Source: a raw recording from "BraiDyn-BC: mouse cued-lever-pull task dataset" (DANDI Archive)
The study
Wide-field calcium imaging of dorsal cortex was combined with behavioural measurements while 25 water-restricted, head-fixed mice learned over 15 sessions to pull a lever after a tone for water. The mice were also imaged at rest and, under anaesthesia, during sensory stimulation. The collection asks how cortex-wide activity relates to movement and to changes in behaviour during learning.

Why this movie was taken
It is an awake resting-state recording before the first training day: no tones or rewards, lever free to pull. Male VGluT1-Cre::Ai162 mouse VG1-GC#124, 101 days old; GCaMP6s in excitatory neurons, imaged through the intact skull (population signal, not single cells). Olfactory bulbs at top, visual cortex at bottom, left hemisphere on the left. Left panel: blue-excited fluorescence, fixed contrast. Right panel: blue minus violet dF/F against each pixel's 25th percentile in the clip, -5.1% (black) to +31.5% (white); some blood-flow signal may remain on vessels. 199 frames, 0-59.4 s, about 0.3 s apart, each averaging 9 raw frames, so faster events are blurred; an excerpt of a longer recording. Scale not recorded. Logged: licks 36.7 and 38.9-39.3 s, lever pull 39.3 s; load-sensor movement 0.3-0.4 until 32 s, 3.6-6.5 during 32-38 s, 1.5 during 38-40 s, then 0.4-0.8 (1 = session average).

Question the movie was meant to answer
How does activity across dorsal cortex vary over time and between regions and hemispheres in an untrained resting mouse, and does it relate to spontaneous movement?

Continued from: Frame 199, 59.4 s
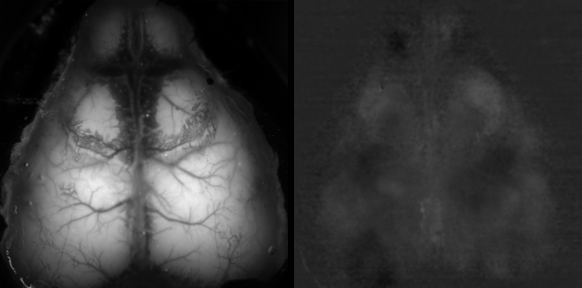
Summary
Excitatory neurons across dorsal cortex fire in regional bouts, probably shaped by thalamic input, cortical connections and arousal; GCaMP6s reports their summed, slowed calcium signal. From 0 to about 31 s, an anterolateral motor-sensory network repeatedly switched on and fell silent on both sides within seconds, with one pause of 6 s. At times medial motor plus posterior lateral cortex, a putative whisker network (15.9, 17.4-18.3 s), fired instead or alongside, while visual cortex followed a partly separate schedule. From 31.5-32.7 s, around the onset of stronger movement, posterior cortex and the olfactory bulbs became broadly active while anterolateral cortex fell to its floor (32.1-32.4 s). It then climbed back to its resting baseline by about 35 s without firing a bout. Paired parietal patches, probably limb and trunk cortex, stood out from 33.6 s. As movement subsided, limb cortex dimmed from about 37 s, then posterior lateral and visual cortex from 39.0 s. Anterolateral bouts resumed at 41.1-41.7 s and regional switching continued to 59.4 s, while the bulb signal took about 10 s to fade. Blood flow contributed little to the brief anterolateral troughs, but probably shaped the sustained posterior signal during movement.

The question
Partly answered. Spatial and temporal variation is clear: regions change within 0.3 to a few seconds, and front, middle and back couple variably. Hemispheres usually match, most closely in frontal motor cortex and least in visual and limb cortex: right visual cortex joined only medially at 26.1 s, and it sank without the left at 57.6-58.8 s. The link to movement is suggestive. Resting bouts recur with low load-sensor movement (0.0, 26.1, 59.4 s), whereas the one stronger movement episode accompanied sustained posterior and bulb activity without anterolateral bouts (32.7-39.3 s). Two companion resting recordings from other untrained mice support part of this: limb cortex and bulbs rose with load-sensor movement in both, visual cortex clearly in one, and frontal cortex did not follow it in either. Cause is not established, whisking and facial movement were not logged, movement is known only in 2 s averages, and a weaker version of the same pattern occurred at 3.6-4.8 s with the sensor quiet. The 36.7 s lick evoked no clear response; a small frontal-to-lateral rise at 39.6-39.9 s followed the later licks and lever pull and may be a response.

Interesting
1. Anterolateral cortex fired no bout for about 10 s around movement, then resumed at 41.1 s. Only the first second was deeply silent; afterwards it sat near its resting baseline. Arousal may suppress its resting rhythm. The absence of bouts is clear, but its cause is only moderately certain, because a 6 s pause also occurred at rest. Test: record spiking with pupil and face video across many movements, and silence or stimulate neuromodulatory inputs.

2. Both olfactory bulbs brightened from 31.8 s, peaked near 35.7 s and again at 38.4-38.7 s, and outlasted the movement. They also rose at 3.6-4.8 s and weakly at 57.0-58.2 s without it. Sniffing could drive mitral and tufted cells. Confidence is moderate: the rise is present in blue fluorescence before correction, but slight motion could contribute. Test: measure respiration, block a nostril, and image a calcium-insensitive fluorophore.

3. Posterior lateral and visual cortex strengthened from 31.5 s, before the sensor average rose in the 32-34 s bin. Arousal or whisking may precede body movement. Confidence is low: one event, coarse movement timing, and a similar rise at 3.6 s that led to no logged movement. Test: align unaveraged frames to the full load-sensor trace over many movement onsets, with whisker and pupil video.

